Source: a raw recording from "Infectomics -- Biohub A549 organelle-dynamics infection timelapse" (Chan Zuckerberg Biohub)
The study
Live A549 human lung adenocarcinoma cells carrying a fluorescent organelle reporter and a viral-infection sensor are imaged over time on Mantis, a combined label-free and light-sheet microscope. Conditions with this marker: uninfected, Zika virus (MOI 5) and dengue virus (MOI 5).

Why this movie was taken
It is one field of an uninfected control (well B4; no virus or vehicle added), for comparison with infected wells. It was not chosen for any event. Top panel: fluorescence, green = G3BP1 (cytosolic; gathers in stress granules), magenta = mCherry viral sensor. From general knowledge, not the record, such sensors are anchored in the endoplasmic reticulum and move into the nucleus when viral protease cuts them. Bottom panel: label-free phase, same field, one plane. 22 frames, 27.8 min apart, 5 to 14.73 h after the plate's other wells were infected (assuming the archive's time is that of the first frame); 0.190 µm per pixel. Fluorescence is a projection that may miss part of the cell depth, shown with fixed contrast and gamma 0.7; bright parts can saturate. Bleaching, drift and focus are uncorrected. Other B4 fields may overlap this one.

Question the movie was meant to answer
Without virus, how do G3BP1 distribution, sensor location, and cell shape and behaviour change, if at all, over these hours?

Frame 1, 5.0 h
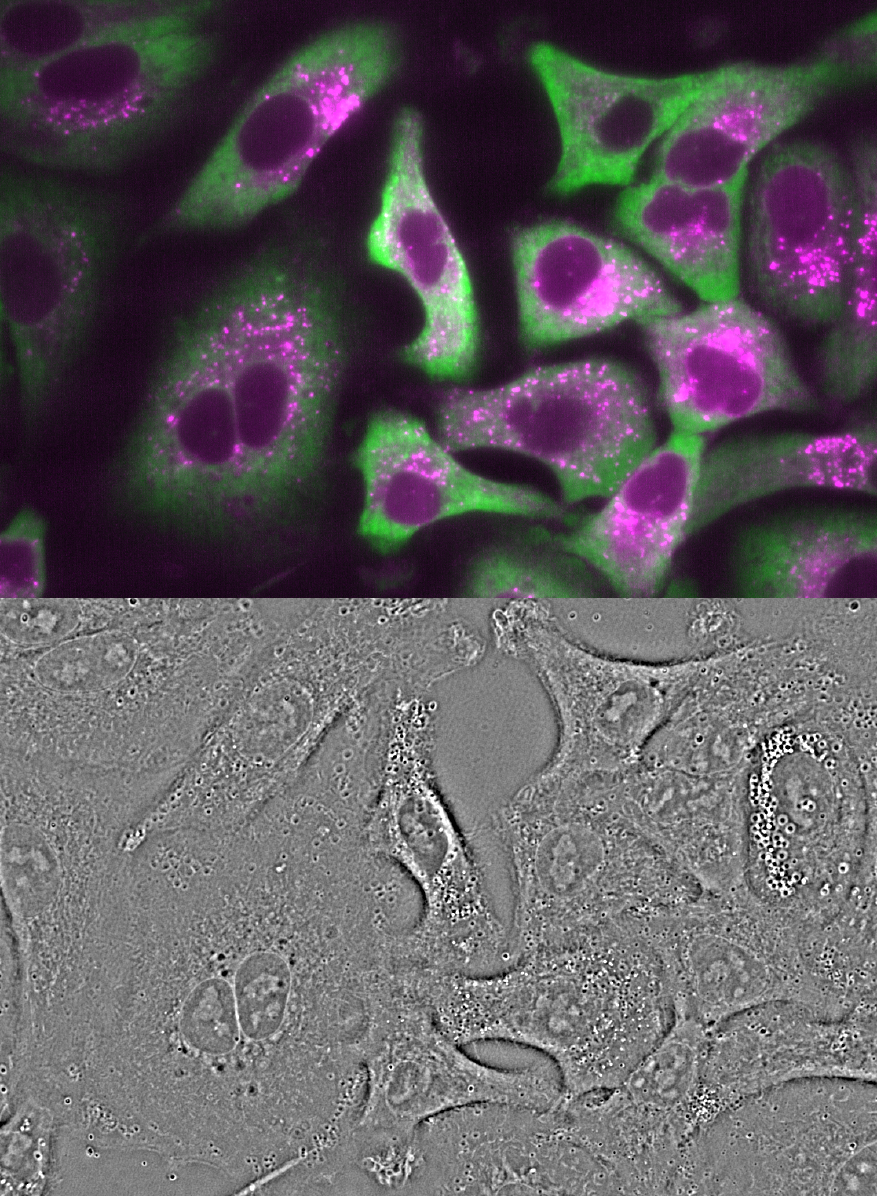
These are A549 cells, a lung adenocarcinoma line with alveolar type II-like traits, growing as a loose sheet. G3BP1 is an RNA-binding protein that normally stays dispersed in the cytosol. When stress stalls translation and releases mRNA from polysomes, G3BP1 binds it and condenses into stress granules. The viral sensor should stay tethered to ER membrane until a flavivirus protease frees it to enter the nucleus. With no virus here, the movie tests how quiet both reporters remain as the cells go about normal life.

At this point the cells look unstressed by the G3BP1 criterion: it fills the cytoplasm smoothly, is excluded from nuclei, and forms no obvious granules. It looks brighter in compact cells than in the broad, flat ones, which could reflect thickness as well as expression. The sensor is mostly outside the nucleus, in a haze and many juxtanuclear puncta. Those puncta are probably lysosomes or other endomembrane deposits, since mCherry resists acidic degradation. Nuclei carry a weak, even signal, a baseline that need not mean cleavage.

The population is heterogeneous: one large spread cell has two abutting nuclei, several nuclei are lobed, and one cell is packed with refractile vesicles, perhaps lipid droplets or lamellar bodies. Phase shows nucleoli within intact nuclei, and cell-free gaps leave room to migrate.

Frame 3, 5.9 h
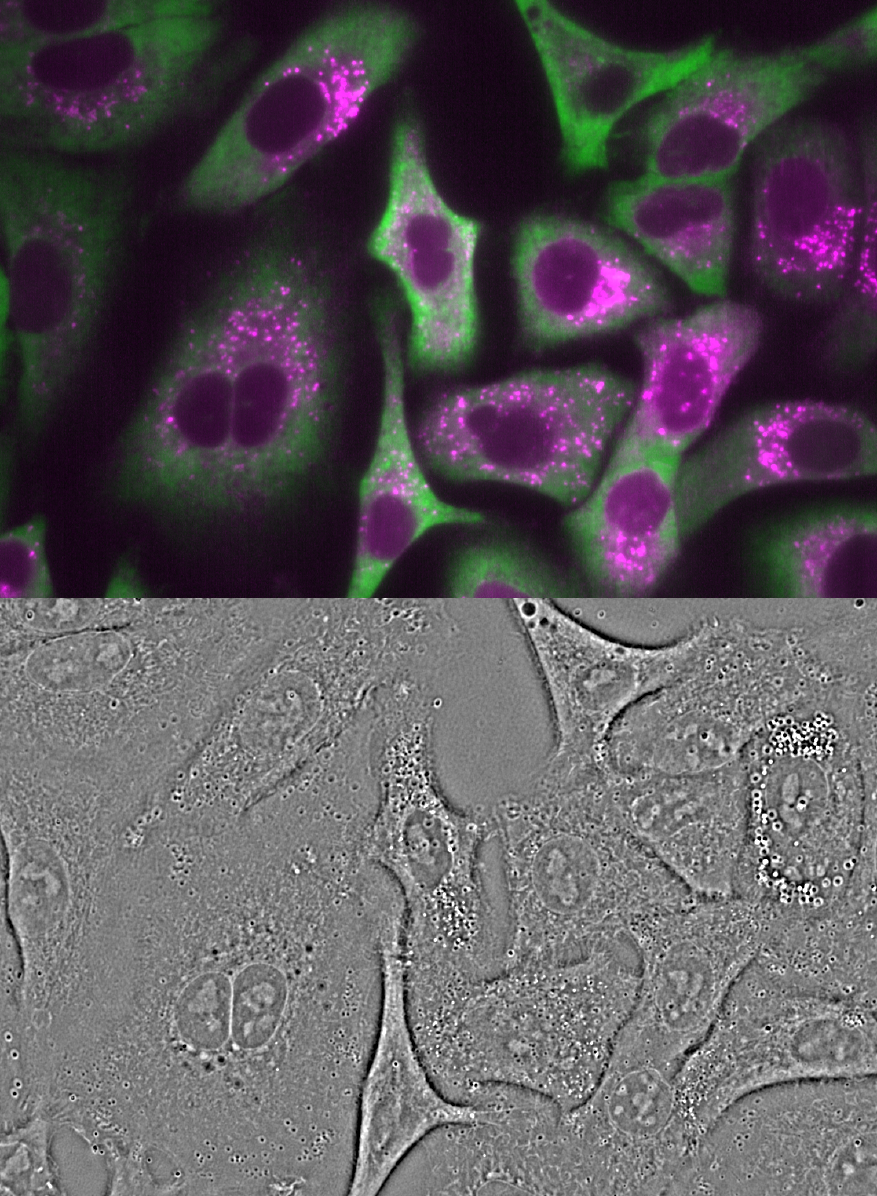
The cells are remodelling their shape and contacts without any sign of a stress response. The clearest case is the small cell below the spindle-shaped one: it withdrew most of its long lateral arm, stretched a thin process up beside its neighbour, and its body and nucleus shifted the opposite way. Actin protrusion, adhesion turnover and actomyosin contraction probably drive this. The granular cell beside it rounded, then broadened again, and phase shows the slit beneath it closed. The spindle-shaped cell widened, while the binucleate cell barely moved, so motility differs between neighbours.

G3BP1 follows these changes as smooth cytosol and forms no granules, so reshaping alone does not trigger condensation. The sensor also remains mainly cytoplasmic, with no convincing nuclear gain. Puncta over one elongating cell's nucleus probably lie above or below it in the projection rather than reporting cleavage. In the vesicle-packed cell, the refractile bodies redistributed from one flank toward both ends, suggesting active organelle transport or cytoplasmic rearrangement.

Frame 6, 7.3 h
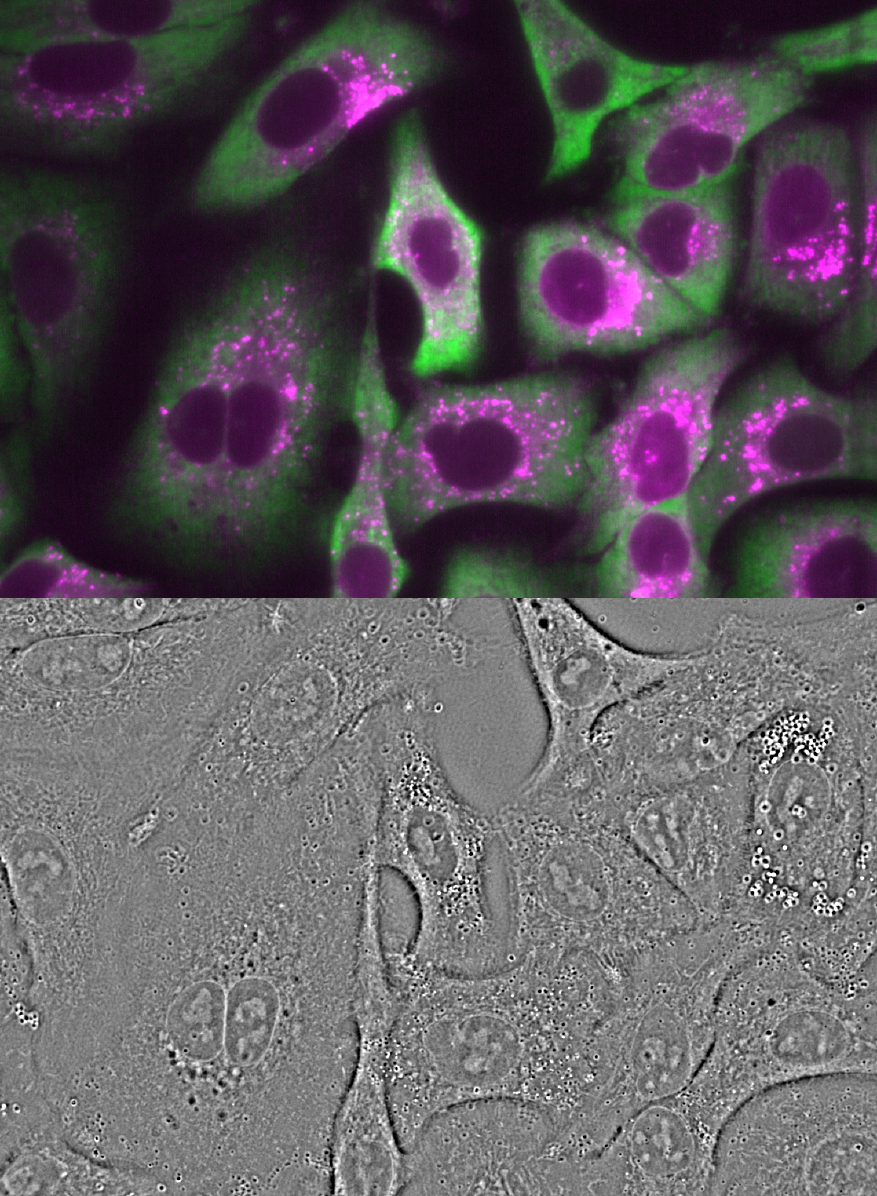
The cells keep remodelling their contacts, with no sign of stress or sensor cleavage. The small cell has lost most of what remained of its lateral arm and moved further down, leaving a long process along its spindle-shaped neighbour. Between 6.9 and 7.3 h the neighbour's adjoining edge pulled back, opening a rounded gap. Its smooth concave rim suggests contractile tension between remaining attachments. The triangular cell spread to form a straight border with the cell beside it, whose nucleus became kidney-shaped, its notch facing the sensor puncta, perhaps around a crowded centrosomal region.

G3BP1 stays smooth. Its bright patch at the spindle cell's lower end is probably thick cytoplasm, since no discrete granules appear. The puncta over one nucleus rearranged as that cell spread, still favouring vesicles above or below it, while nuclear haze did not clearly rise. In the vesicle-packed cell, refractile bodies cleared the flank and gathered at both ends. The upper cluster has few sensor puncta, so most of those bodies are probably a different compartment, perhaps lipid droplets.

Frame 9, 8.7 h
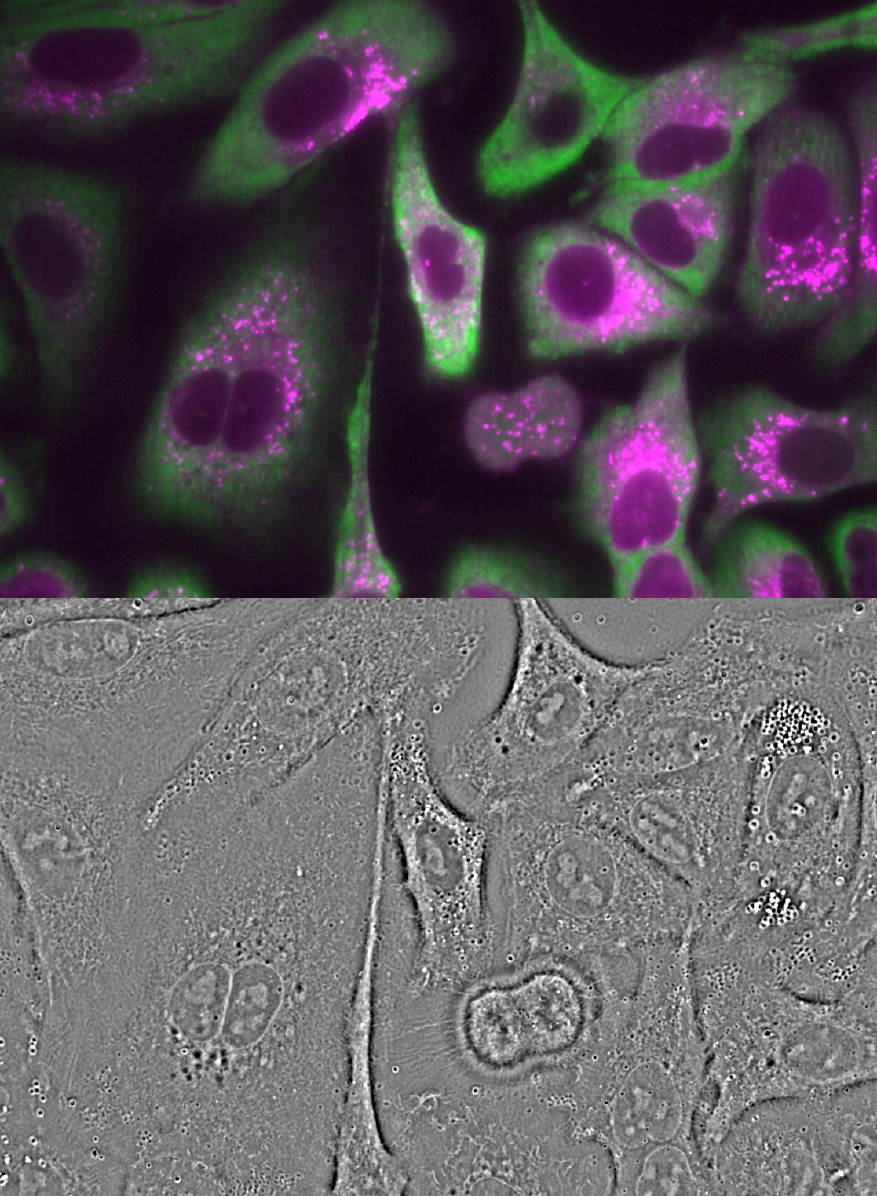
The cell below the spindle-shaped cell enters mitosis and divides, so this untreated population is still proliferating. It is still spread at 7.8 h. By 8.2 h its margins have pulled in, its nucleus is hard to make out in phase, and the former nuclear zone is notched and darker in sensor than the interphase nucleus was, with puncta clustered on both sides: consistent with condensed chromosomes in early mitosis. By 8.7 h it is rounded, with a cleavage furrow and fine retraction fibres. An actomyosin ring is probably splitting it. Symmetric lobes without blebs argue against apoptosis. A second cell near the lower right is rounded by 7.8 h, and by 8.2 h two smaller cells with nuclei lie in its place, probably its daughters.

G3BP1 gives the clearer sign of nuclear envelope breakdown: it partly fills the second cell's chromosome zone at 7.8 h and evenly fills the furrowing cell at 8.7 h, yet forms no visible granules. Sensor haze also spans both lobes at 8.7 h, but probably as ER around the chromosomes, since they excluded it earlier; nothing here suggests cleavage. The puncta scatter into both lobes.

In the neighbour whose puncta overlay its nucleus, they now form a juxtanuclear cap, supporting the overlap reading. The small cell's process has thinned to a thread, separating from the spindle cell, while the bright G3BP1 cell above spreads a broad foot into the open space.

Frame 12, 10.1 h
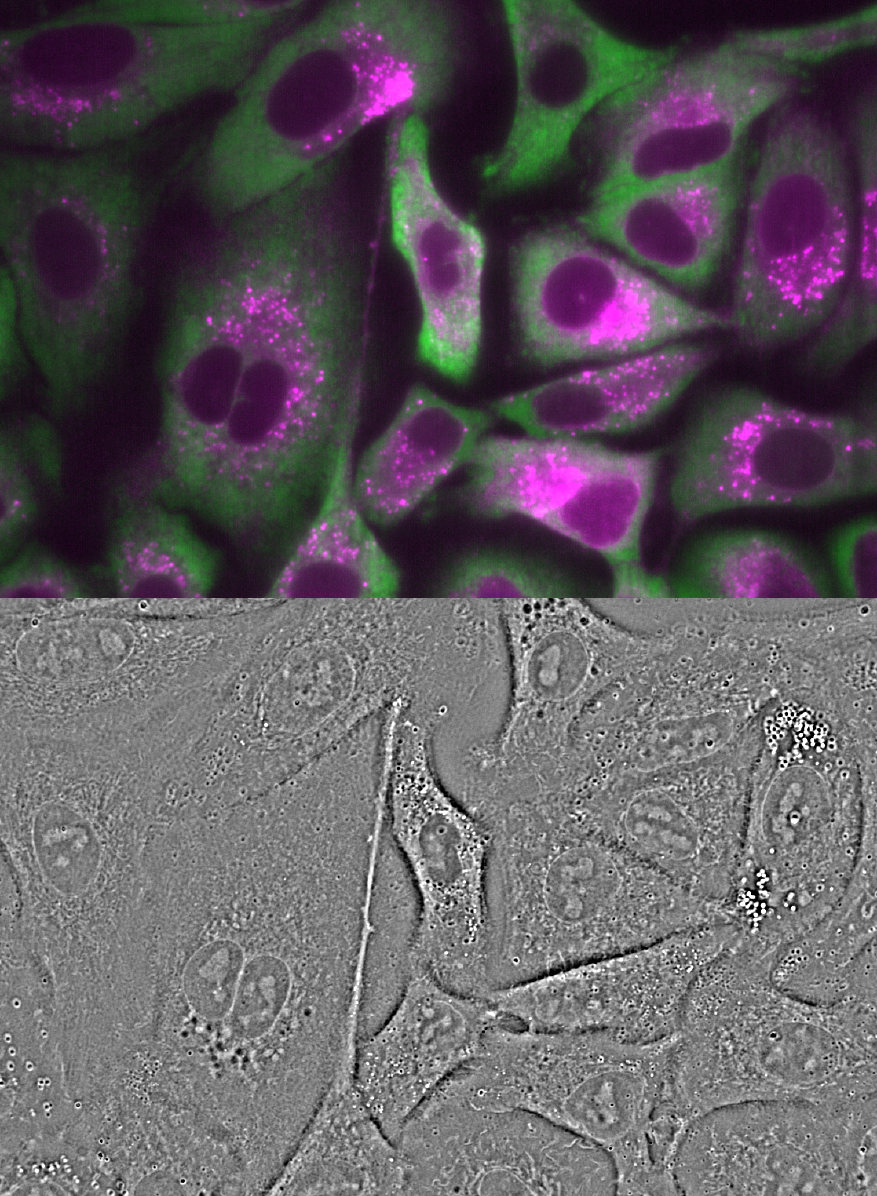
The mitotic cell completes its cleavage and its daughters return to interphase architecture within about an hour and a half. By 9.2 h two compact cells are joined by a narrow bridge, probably around a midbody; abscission cannot be judged here. Their reforming nuclei still hold visibly more G3BP1 than interphase nuclei, probably cytosol trapped or not yet exported after the open phase. By 9.6 h each has a clear, sensor-poor nucleus, and by 10.1 h phase shows nucleoli. The daughters spread in opposite directions, one stretching along the triangular cell's edge, while their tapered ends stay together. Sensor is again higher in the cytoplasm than in the nucleus, as expected of an uncleaved reporter, and G3BP1 remains smooth.

The neighbour with the dense puncta cap withdraws its upward arm by 9.2 h, then spreads sideways beneath the daughters. Its cap swings from above the nucleus to that new front, suggesting that the centrosome and endomembranes reoriented with polarity.

The small cell's thread drains of cytoplasm but stays anchored at its tip, while its nucleus moves back toward it. The bright G3BP1 cell narrows its foot to a point, then broadens it again.

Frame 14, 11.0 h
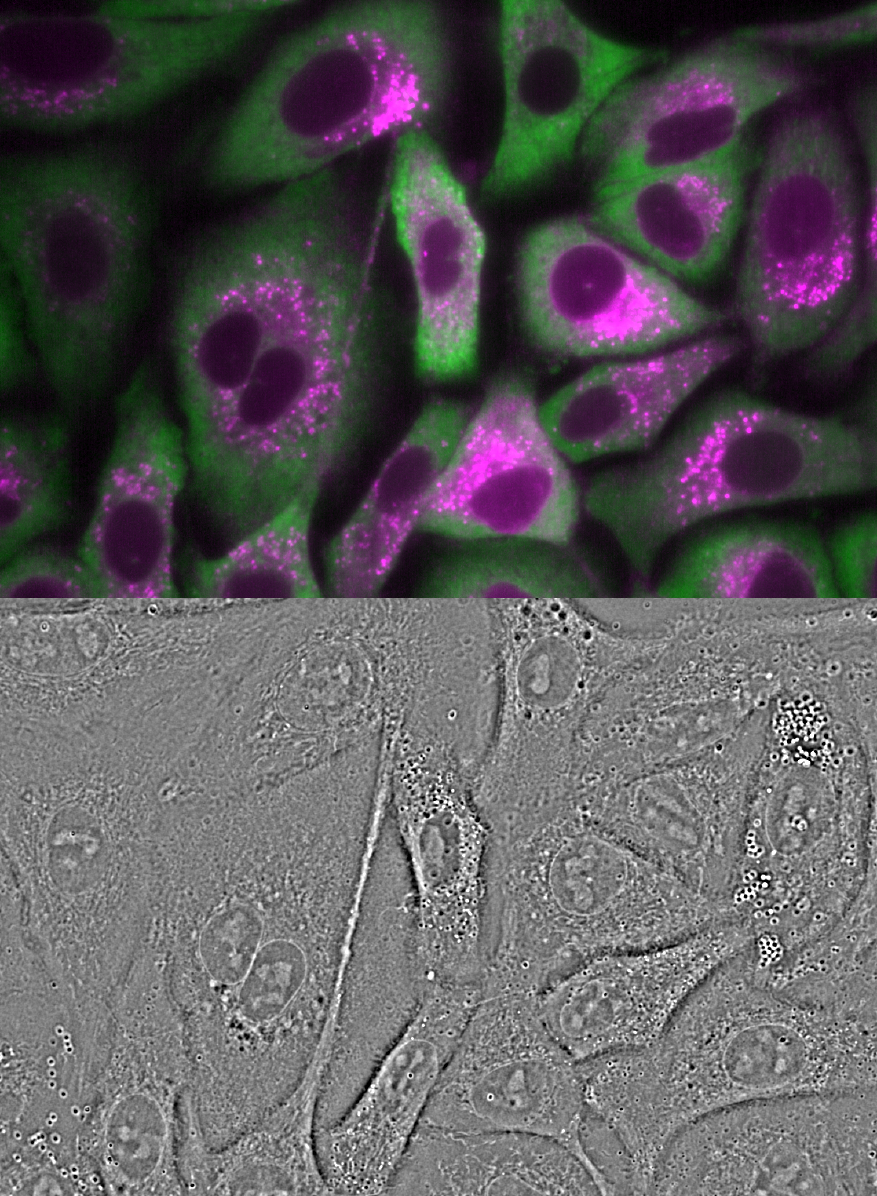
The daughter cells complete their separation, and a migrating neighbour moves into the space between them. By 10.6 h their facing ends have blunted, with only a fine strand between them in phase; by 11.0 h no bridge is visible. This fits abscission, though the strand could be a retraction fibre. Each daughter keeps most of its sensor puncta on the side away from its sister, and one elongates that way, so they are probably polarising in opposite directions.

The neighbour with the dense puncta cap pushes a narrow point between them by 10.6 h and broadens it into a wedge by 11.0 h. Its opposite corner withdraws, its nucleus follows, and its puncta spread toward the wedge, again linking endomembrane position to the advancing front.

The binucleate cell, nearly still at first, is now on the move: its paired nuclei shift about 6 µm toward the upper puncta-rich cell and turn together by about 20° in under an hour. They remain abutting, so they are moving as one unit, probably pulled by the cytoskeleton of a repolarising cell.

In the vesicle-packed cell, the lower refractile cluster loosens along the flank, so the earlier clearing was reversible. The spindle cell's G3BP1 looks mottled, probably because its many vesicles exclude cytosol; no clear stress granules form. Nuclear sensor shows no convincing gain.

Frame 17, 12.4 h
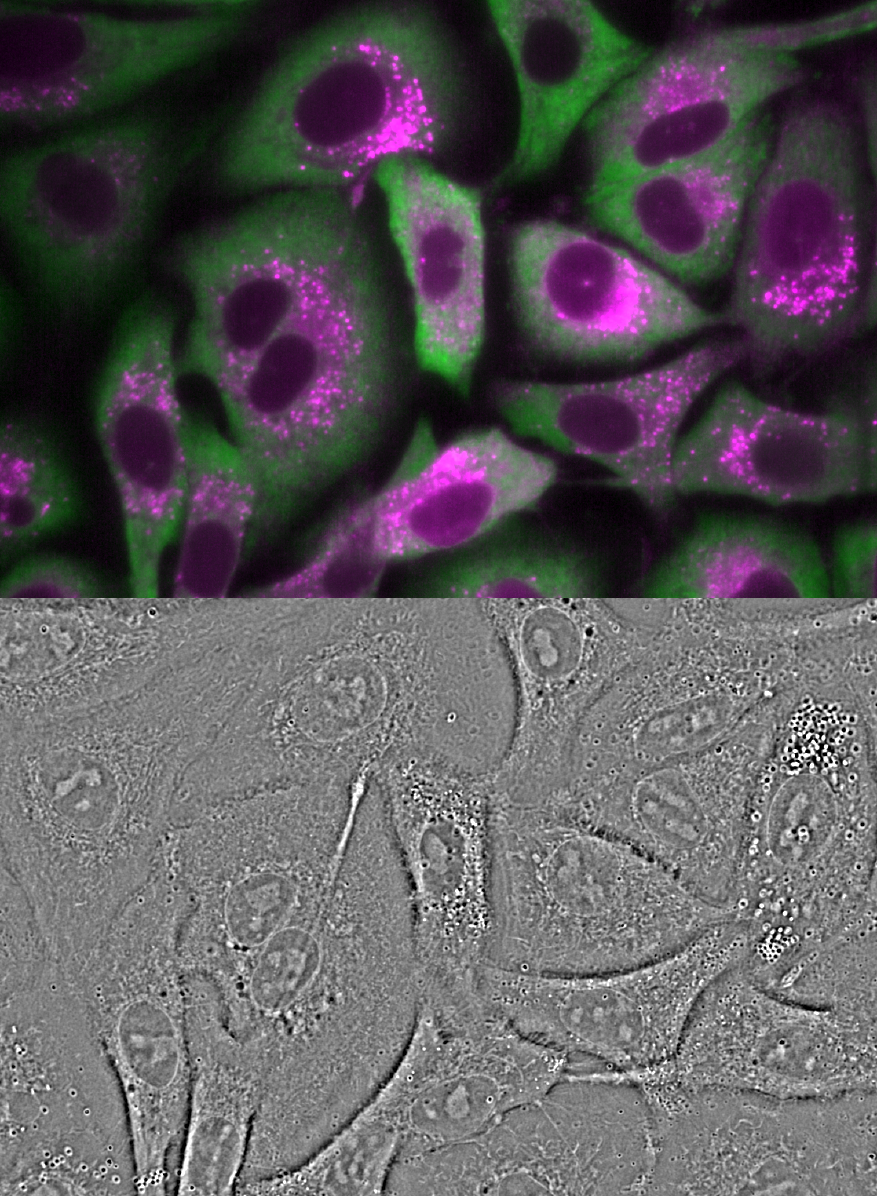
The small cell probably loses its long trailing process: sensor and refractile material disappear from the thread's lower part and shorten stepwise toward its anchored upper tip, ending by 12.4 h as a compact remnant beside the upper puncta-rich cell. That direction suggests it was severed near the small cell, or less likely belonged to the upper cell all along. Shortening over an hour or more points to slow collapse or drainage, since elastic recoil would take seconds. The small cell now sends a new arm along the binucleate cell, beside a rounded gap that opened after 11.9 h, while the elongated cell at its other side migrates upward. The binucleate cell's nuclei turn by roughly another 20° and shift about 6 µm, still paired.

The cap-bearing neighbour gives up its wedge between the daughters. It points an arm sideways by 11.9 h but pulls that end back by 12.4 h, while its nucleus moves about 11 µm the other way, so the cell is translocating rather than only stretching. The left-hand daughter travels in the same general direction: partly overlapped by the cap-bearing cell, its nucleus slides roughly 20 µm away from its sister. The right-hand daughter broadens as the adjacent cell withdraws its arm, leaving taut fibres below it.

G3BP1 stays granule-free and nuclear sensor shows no convincing gain, even through this remodelling.

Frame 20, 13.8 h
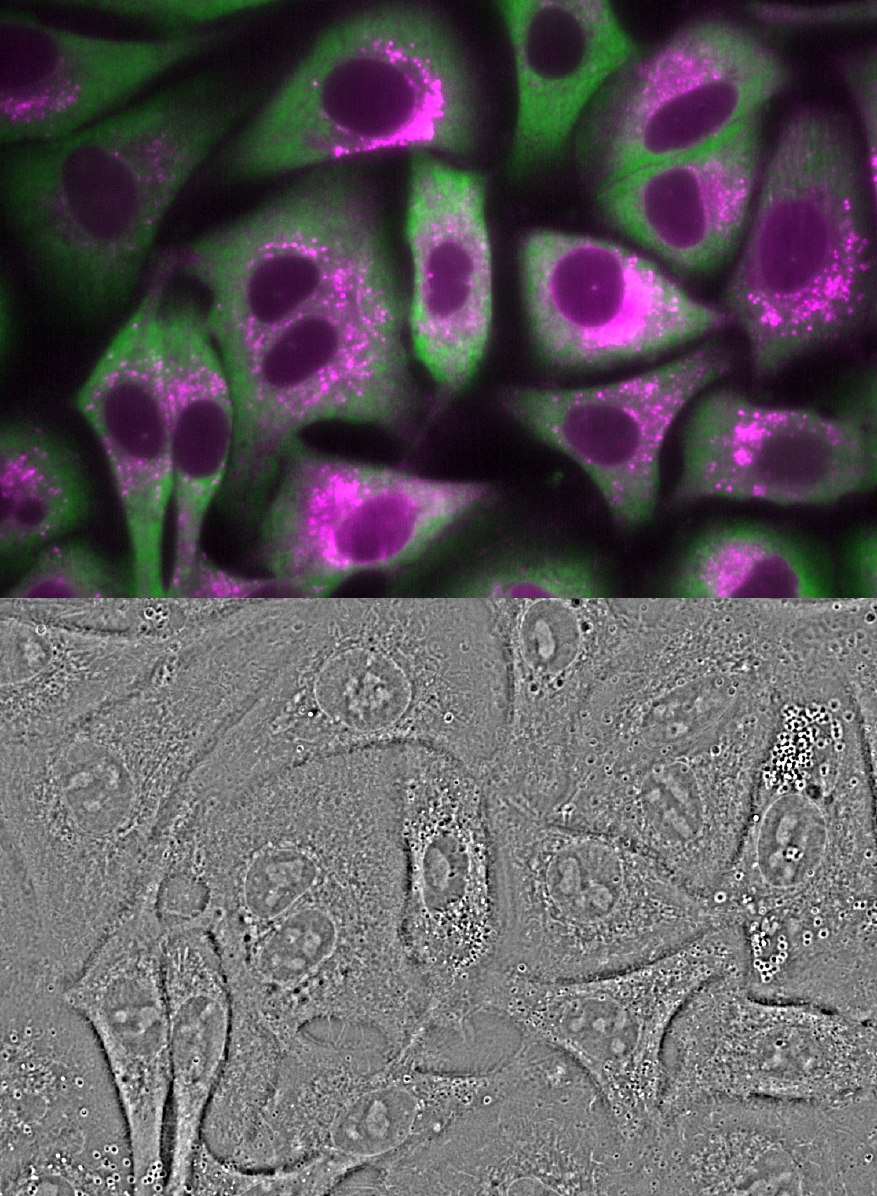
The small cell now migrates upward, its nucleus advancing about 23 µm along the binucleate cell in 1.4 h until it sits flank to flank with the elongated cell's nucleus. Its arm fills the earlier gap, and another rounded gap lies ahead of both cells. Losing its trailing process may have freed it to move this way, though the movie cannot show that one caused the other.

The remnant of that process vanishes by 12.9 h beside the upper puncta-rich cell, whose puncta then line up along its lower border. Uptake or retraction into that cell is possible, but detachment also fits.

The cap-bearing cell gives up its upward arm and spreads toward the binucleate cell; its puncta move to that broad side as its opposite end tapers, again coupling endomembranes to polarity. Above it, two smooth-rimmed gaps open around fine strands, suggesting contractile edges held by remaining attachments. The spindle-shaped cell's lower tip thins to a strand and withdraws.

G3BP1 still forms no granules, and nuclear sensor shows no convincing gain.

